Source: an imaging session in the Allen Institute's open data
# Somatostatin cells in visual area AM burst when the eye jumps, while those in V1 wait for a picture

A mouse sits in front of a blank grey screen. In its primary visual cortex (V1), the inhibitory neurons that make somatostatin are almost silent, even when the animal walks. In the anteromedial visual area (AM), cells of the same class break into shared bursts lasting about a second. Nothing on the screen has changed. Most of the bursts follow a saccade, a quick jump of the eye, and mainly a saccade in one direction.

That contrast runs through this recording of three visual areas at once. Somatostatin cells in V1 and the neighbouring lateromedial area (LM) need something to look at, and movement multiplies their response to it. Those in AM also follow the animal's own movements, or what those movements do to the view. The measurements come from one session in one mouse, and the mechanisms offered are interpretations.

## The cells and the experiment

Somatostatin (Sst) cells are known to gather excitation from many nearby pyramidal neurons and to return inhibition to their dendrites. They also trade inhibition with another class of interneuron, the VIP cells, which become active during locomotion. An active Sst population therefore probably limits how strongly incoming signals can drive the local circuit. Much of this knowledge comes from V1. AM lies further up the visual hierarchy, at the border with posterior parietal cortex, where vision meets orienting and navigation.

The mouse was a five-month-old male whose Sst cells carried the calcium indicator GCaMP6f. It had been trained to report changes in a stream of eight natural images and had met these images in 17 earlier sessions. This was its first passive session, with no rewards on offer. For an hour, images flashed for a quarter of a second every three quarters of a second. The image changed 356 times, and 186 flashes were left out. Five minutes of grey screen came before and after, and ten showings of a 30-second film ended the session. The mouse was head-fixed on a wheel. It walked in short bouts for about a tenth of the image hour, at about 5 cm/s.

Two-photon imaging, at about 11 frames per second, followed 65 cells: 28 in V1 (179 and 275 µm deep), 13 in LM (167 µm) and 24 in AM (167 and 267 µm). Six further outlines appeared to be duplicates or fragments and are not counted. Activity is given as a percentage of each cell's resting brightness, a measure that includes background light and is not proportional to firing rate. One exceptional cell in V1 and one in LM, described later, are left out of most averages.

## AM cells burst after saccades

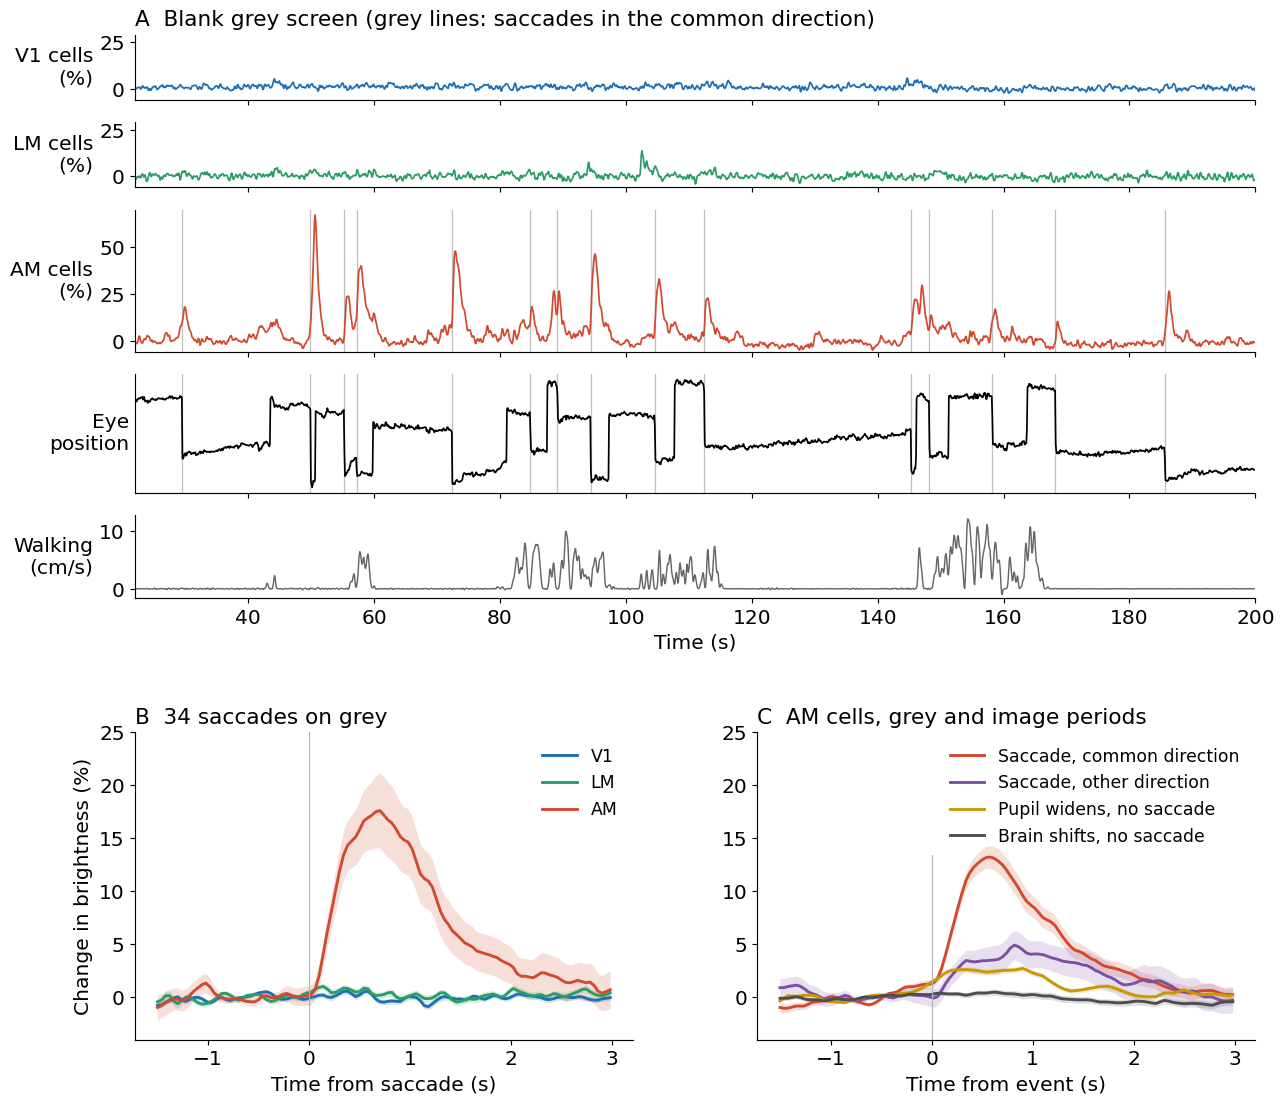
On the grey screen the eye made 34 clear horizontal saccades in one direction and 18 in the other. After saccades in the common direction, 18 of the 24 AM cells brightened more than they did at shuffled times. Only 2 of 28 V1 cells and 1 of 13 LM cells did so. The AM population rose by 13% over the following second, while V1 and LM moved by 0.5% or less.

The burst came after the movement. It was under way by about 0.1 s, peaked at 0.7 s and had fallen by half at 1.3 s. Cells at both depths took part. Of 29 large AM bursts on grey, 18 began with such a saccade, where chance would give one or two. The image hour provided an independent repeat: 60 of 117 bursts began this way, and the same cells led them (a correlation of 0.92 between the two patterns of response).

Direction mattered. On grey, opposite saccades gave 2% instead of 13%. Over the grey and image periods together the figures were 3.5% and 10%. Opposite saccades came mostly during walking, when the difference persisted on grey but was slight during images (5% against 7%). Ten AM cells clearly preferred the common direction and a few preferred the other. Larger saccades tended to bring larger bursts.

Walking, arousal and movement of the brain do not account for the bursts. With the wheel at rest, 93 saccades still gave 12%. Pupil dilations at least as large on average, but without a saccade, gave 2.5%. Shifts of the brain under the microscope without a saccade gave 0.3%. The burst also survived full subtraction of the glow from surrounding tissue. One result does limit the claim: while the still mouse watched images, V1 and LM cells rose after saccades too, by 6% and 3%. What sets AM apart is that it needs no picture.

Other work suggests two sources. The pulvinar, a thalamic nucleus, sends V1 a direction-specific saccade signal that persists when the retinas are silenced (Miura and Scanziani, 2022), and AM might receive something similar. Also, a subtype of Sst cell in parietal cortex is electrically coupled and fires in shared bursts when mice correct their course (Green and colleagues, 2023). Since head-fixed mice try to turn their heads when they make saccades (Zahler and colleagues, 2021), the AM burst could belong to an attempted turn. A plausible guess is that it briefly damps dendritic input as the view changes. But the edge of the screen also sweeps across the retina with each saccade, so a visual cause remains possible.

## Walking multiplies responses in V1 and adds activity in AM

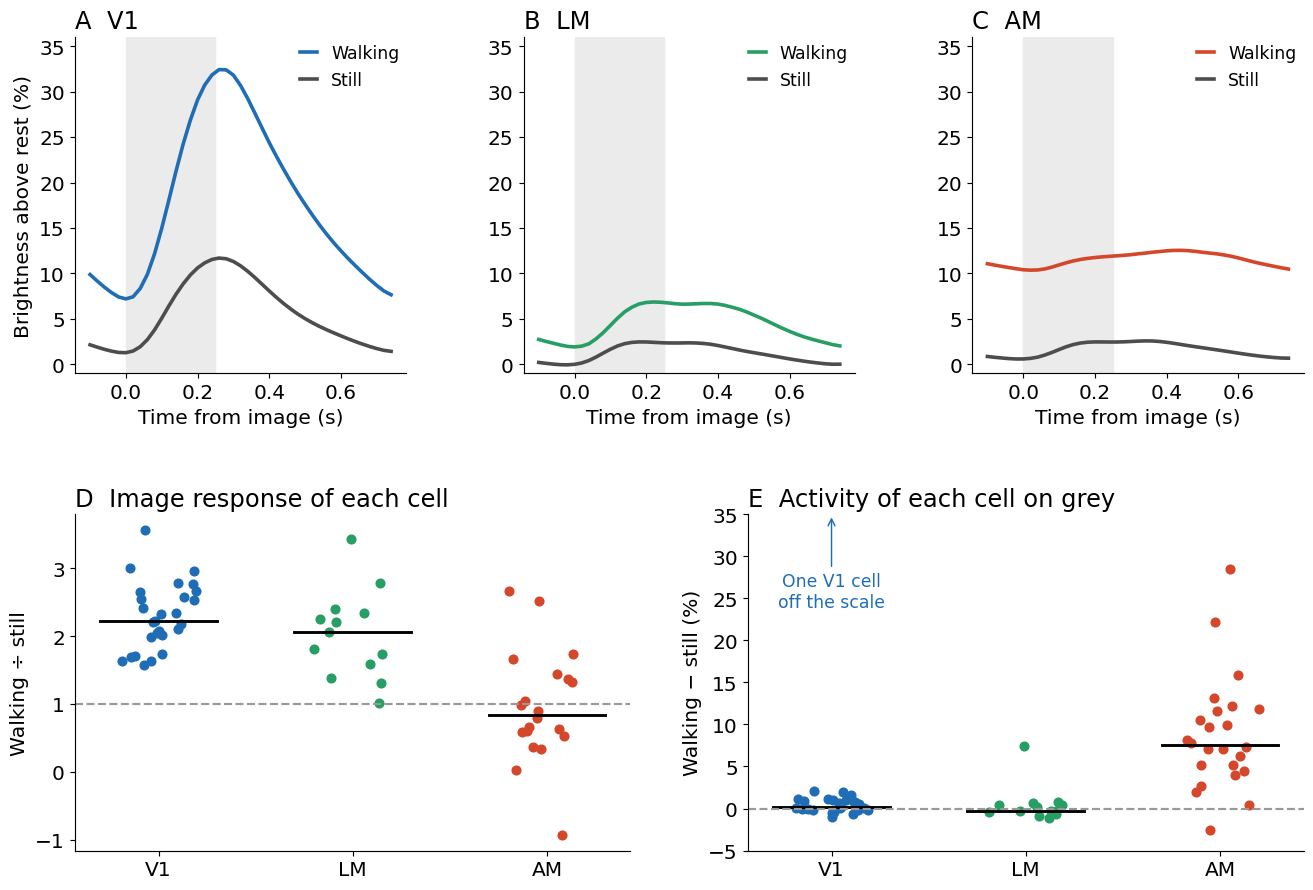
All 27 V1 cells that were excited by images responded more strongly when the mouse walked. The median cell's response grew 2.3-fold, with a range of 1.6 to 3.6. In LM the median factor was 2.0, and 10 of 13 cells increased reliably. Yet on the grey screen, walking changed the median V1 cell by only 0.3% and the median LM cell by −0.2%. In these areas movement acted as a gain on visual drive, and it did little when there was no drive to amplify.

The V1 gain stayed between 2.1 and 2.6 in both halves of the hour, away from saccades, and with the eye near its usual position. Arousal, as read from the pupil, explains only part of it. The pupil began to widen two to three seconds before a walk and was about a third wider during walking than at rest. In the still mouse, V1 responses grew from 7% with the narrowest pupils to 10% with the widest, but walking took them to 19%. At similar pupil sizes, walking still roughly doubled them.

AM behaved differently. Its response to each flash did not grow (median factor 0.8), but its overall level rose. On grey, walking lifted 20 of 24 cells by more than 3%, with a median of 8%, and the result was similar at the start and end of the session. Much of that rise reflects the saccades that accompany walking. In the 11 seconds of grey-screen walking free of saccades and blinks, it shrank to 2%. In 86 such seconds during the images, it remained 8%.

The V1 gain agrees with earlier findings that locomotion raises Sst activity during visual stimulation but not in darkness (Pakan and colleagues, 2016; Dipoppa and colleagues, 2018). The probable reason is that Sst cells inherit the boosted visual responses of the pyramidal cells around them. The silence on grey is unexpected, however: in both studies a grey screen was enough for locomotion to excite Sst cells. This mouse's brief, slow walks may have been too weak a drive. AM looks more like parietal cortex, where Sst cells rise strongly as arousal increases (Khoury and colleagues, 2023).

## One passage of film drives AM and LM hardest, and the mouse brakes

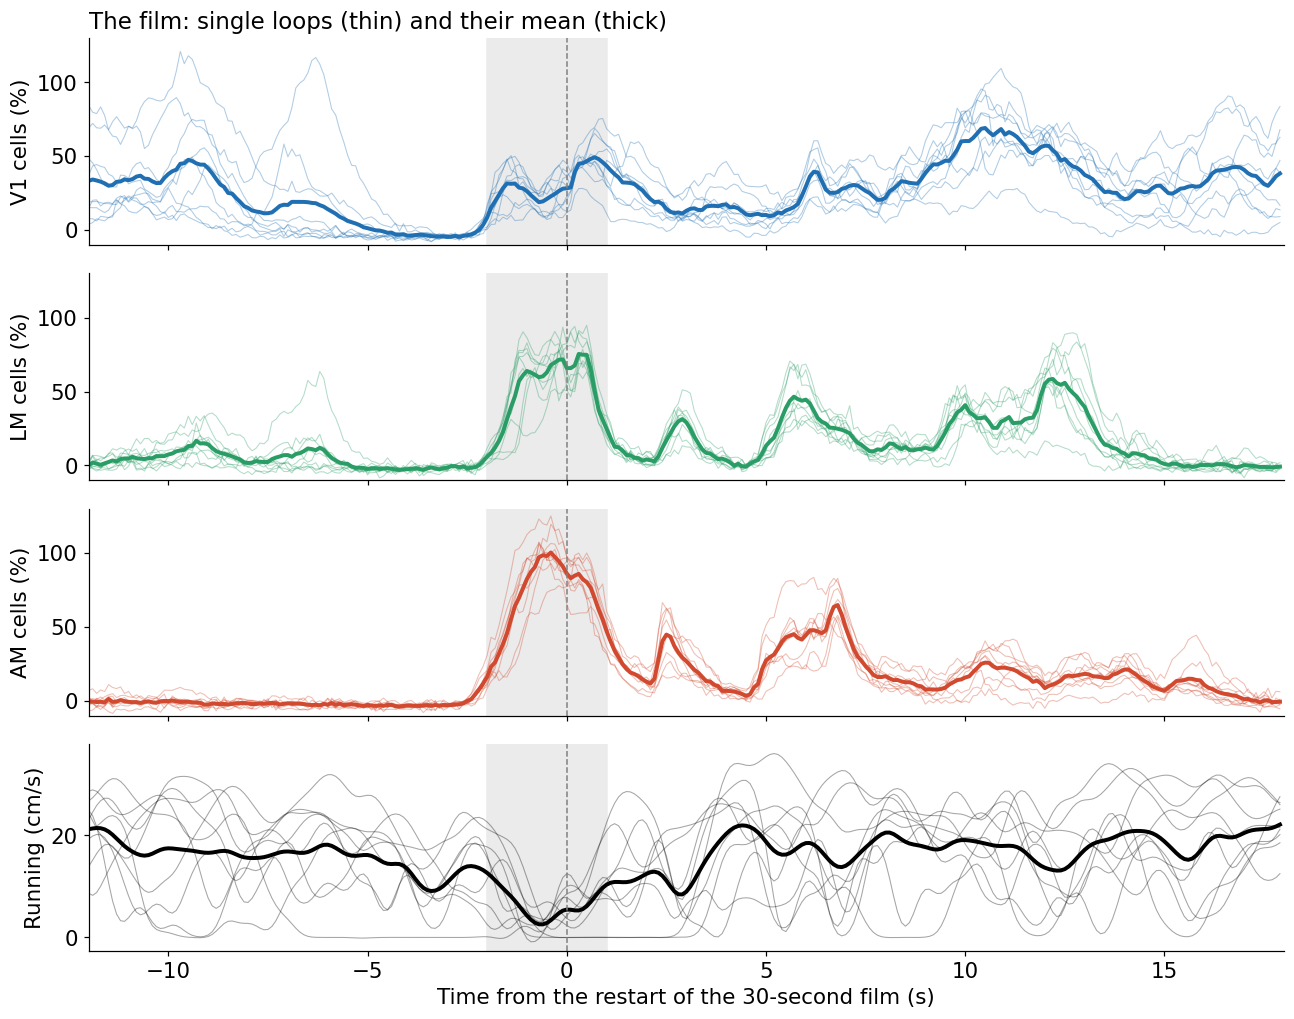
When the film began, the mouse started to run. It kept moving for 93% of the five minutes, at about 16 cm/s. The film drove 64 of the 65 cells in a repeatable way. The median correlation between two showings was 0.52 for V1 cells, 0.64 in LM and 0.69 in AM. AM's lead came from one passage, described below; without it, all three areas lay between 0.5 and 0.6.

LM cells gained most from the film. The median cell averaged 14% above rest, against 1% during images in the still mouse and 4% during images in the walking mouse. The corresponding figures in V1 were 19%, 5% and 10%. The film played without gaps and the mouse ran three times faster, so this need not be a preference for moving scenes.

About two seconds before the film ended and looped, AM and LM cells surged, while V1 only climbed from a lull back to its film average. The AM population roughly doubled in brightness on every loop, with or without a saccade, although nine of its 24 cells rose by less than 10%. At the same passage the mouse slowed from its usual 17 cm/s to 4 cm/s, and its speed followed the film more closely than shuffled timing allows. The surge began before the cut, so the cut cannot have started it. The AM cells that responded most here were largely those that burst after saccades on grey (rank correlation 0.73), but they also led in other passages and may simply be the most responsive cells.

For roughly ten seconds of each loop, AM cells lay at or below their grey-screen level although the mouse was running hard. Thirteen saccades in the preferred direction fell in that stretch, and they produced no burst (0.1%). Elsewhere in the film, too, saccades added nothing to what the same moment drew on other loops. If a motor signal reaches these cells, the film or the fast running can override it.

One guess is that AM Sst cells respond to a sweep of the whole scene, and that a sweep in the film also makes the mouse brake. It leaves unexplained why saccades across the film did nothing, and the film's frames were not available to test it. Nothing here shows that the inhibition causes the braking.

## V1 cells differ in their favourite image but agree on the worst

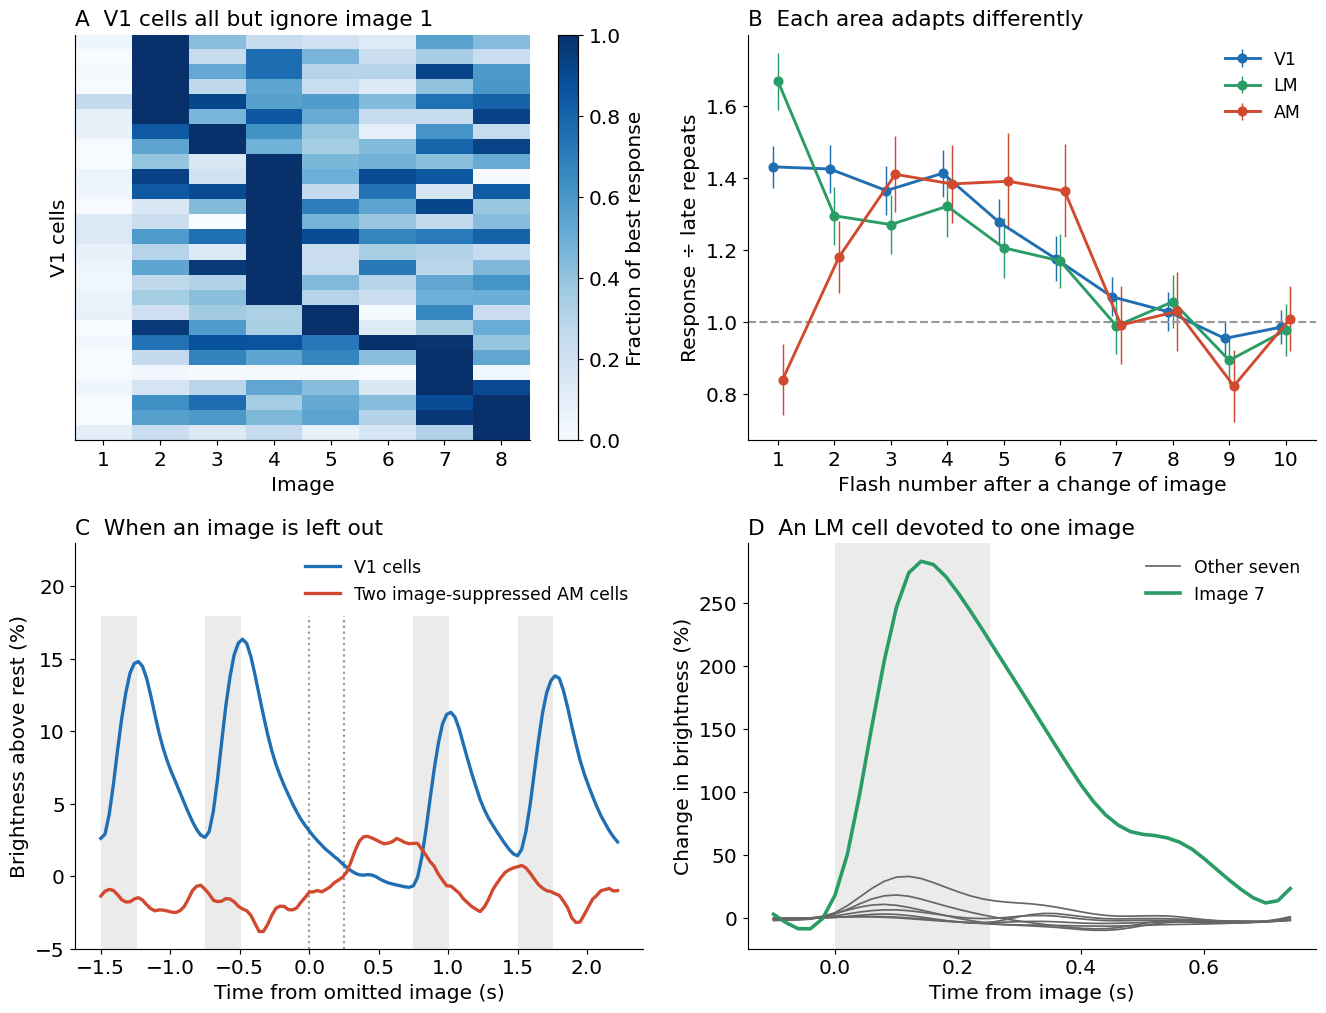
Images excited 27 of 28 V1 cells, all 13 LM cells and 20 of 24 AM cells. Responses reached half their height in about 0.1 s. The median cell's response to its best image fell from 15% in V1 to 5% in LM and 3% in AM. The typical responsive cell answered seven of the eight images in V1, six in LM and three in AM, although weaker responses are also harder to detect.

This activity carried information about the picture. From a single flash, 13 cells identified the image in held-out trials 54% of the time in V1, 50% in LM and 35% in AM, against a chance level of 12.5%. Without its one sharply selective cell, LM fell to 33%. All the V1 cells together reached 74%.

The V1 cells spread their preferences over seven images, but they all but ignored the eighth (image 1 in the figure). It drew a mean response of 0.9%, against 7% to 13% for the others, and it was the weakest image for 22 of the 27 cells. Walking did not rescue it: 1.4%, against 21% for the rest. LM cells responded to it about as well as to several other images.

Sst cells in V1 are known to prefer large, high-contrast patterns. An untested guess is that this picture has little contrast in the part of the scene that this patch of V1 views. If so, a shared pool of local excitation sets whether the Sst cells respond at all, and each cell's own inputs set its favourite.

The effect of gaze fits such dependence on position. When the eye pointed the same way on two showings of the film, V1 responses correlated at 0.62. When it differed by about one saccade or more, they correlated at 0.31. AM cells were more tolerant, falling from 0.74 to 0.55. Some of what looks like noise in V1 is probably just the mouse looking elsewhere.

## After an image change, each area follows its own time course

In the still mouse, V1 cells responded 43% more to the first flash of a new image than to late repeats of that same image. They held this level for four flashes, then declined to their settled level by the seventh or eighth, about five seconds after the change. LM cells began 67% above their settled level and lost over half of that excess by the second flash.

AM cells gave no extra response to the change. Their first response was 0.84 of the settled level, not reliably different from it. They then built up to about 1.4 by the third flash before declining. These AM responses are small, so their time course is the least certain of the three.

All three patterns remained when flashes near saccades were set aside, and the pupil varied by only about 1% across the sequence. The decline probably reflects adaptation in the excitatory cells that feed the Sst cells. Excitatory synapses onto Sst cells are known to strengthen with repeated use, which might prolong the V1 response and delay the AM one. Whatever the cause, the Sst signal in V1 does not single out the moment of change, because the second flash is as effective as the first.

## An omitted image brings silence

When a flash was left out, V1 and LM activity simply decayed to about its grey-screen level. The next flash drew a rise of ordinary size, from a lower start and so to a lower peak. This matches the wider dataset, in which omissions excite VIP cells and slightly lower Sst activity (Najafi and colleagues, 2025).

Only three of the 65 cells clearly brightened during omissions, and all three were suppressed by images. Two in AM rose by 2% and 6%, to roughly the level they held on a grey screen. The exceptional V1 cell rose by 5%, mainly early in the hour. Release from suppression could explain them, without any signal of surprise.

## Three cells that break the rules

One LM cell responded almost exclusively to a single image. It brightened by 216% to that image and by at most 18% to any other. Its response stood out on 98% of 566 presentations and did not fade over the hour. It was also the fastest cell measured, reaching half height in about 0.06 s. The film, which drove its neighbours so well, raised it by only 3% on average. A V1 cell had the same habits and the same favourite, with a 37% response to that image, under 2% to the others and no net rise during the film.

These two may not be typical Sst cells. A few percent of the cells labelled in this mouse line are fast-spiking interneurons (Hu and colleagues, 2013), although such sharp selectivity would be more typical of a pyramidal cell. Their identity cannot be settled from activity alone.

The third cell, in the deeper V1 plane, was the reverse of its neighbours. Images suppressed it, and on the opening grey screen it responded to saccades and rose by 148% during walking. Its activity then dwindled through the session, and on the closing grey screen walking did nothing to it. Its resting brightness fell by only 6%, and it still gave occasional large transients during the film, so it had not simply left the field of view. It may belong to an Sst subtype driven by arousal, but the reason for its fading is unknown.

## What this suggests about the circuit

In this mouse, one class of inhibitory cell reported different things in different areas. In V1 it tracked the picture and depended on gaze, scaled by locomotion and by recent repetition. In LM it was most active during the film and favoured the first flash of a new image. In AM it came in shared bursts tied to gaze shifts and to particular moments of the film. The simplest account is that Sst cells everywhere sample their local excitatory network, and that the networks differ.

Each area was seen through one small field, however, so differences between areas could partly reflect which part of the visual scene each field covered. Recording AM in complete darkness, while measuring attempted head turns, would show whether its bursts come from the movement or from what the movement does to the view.

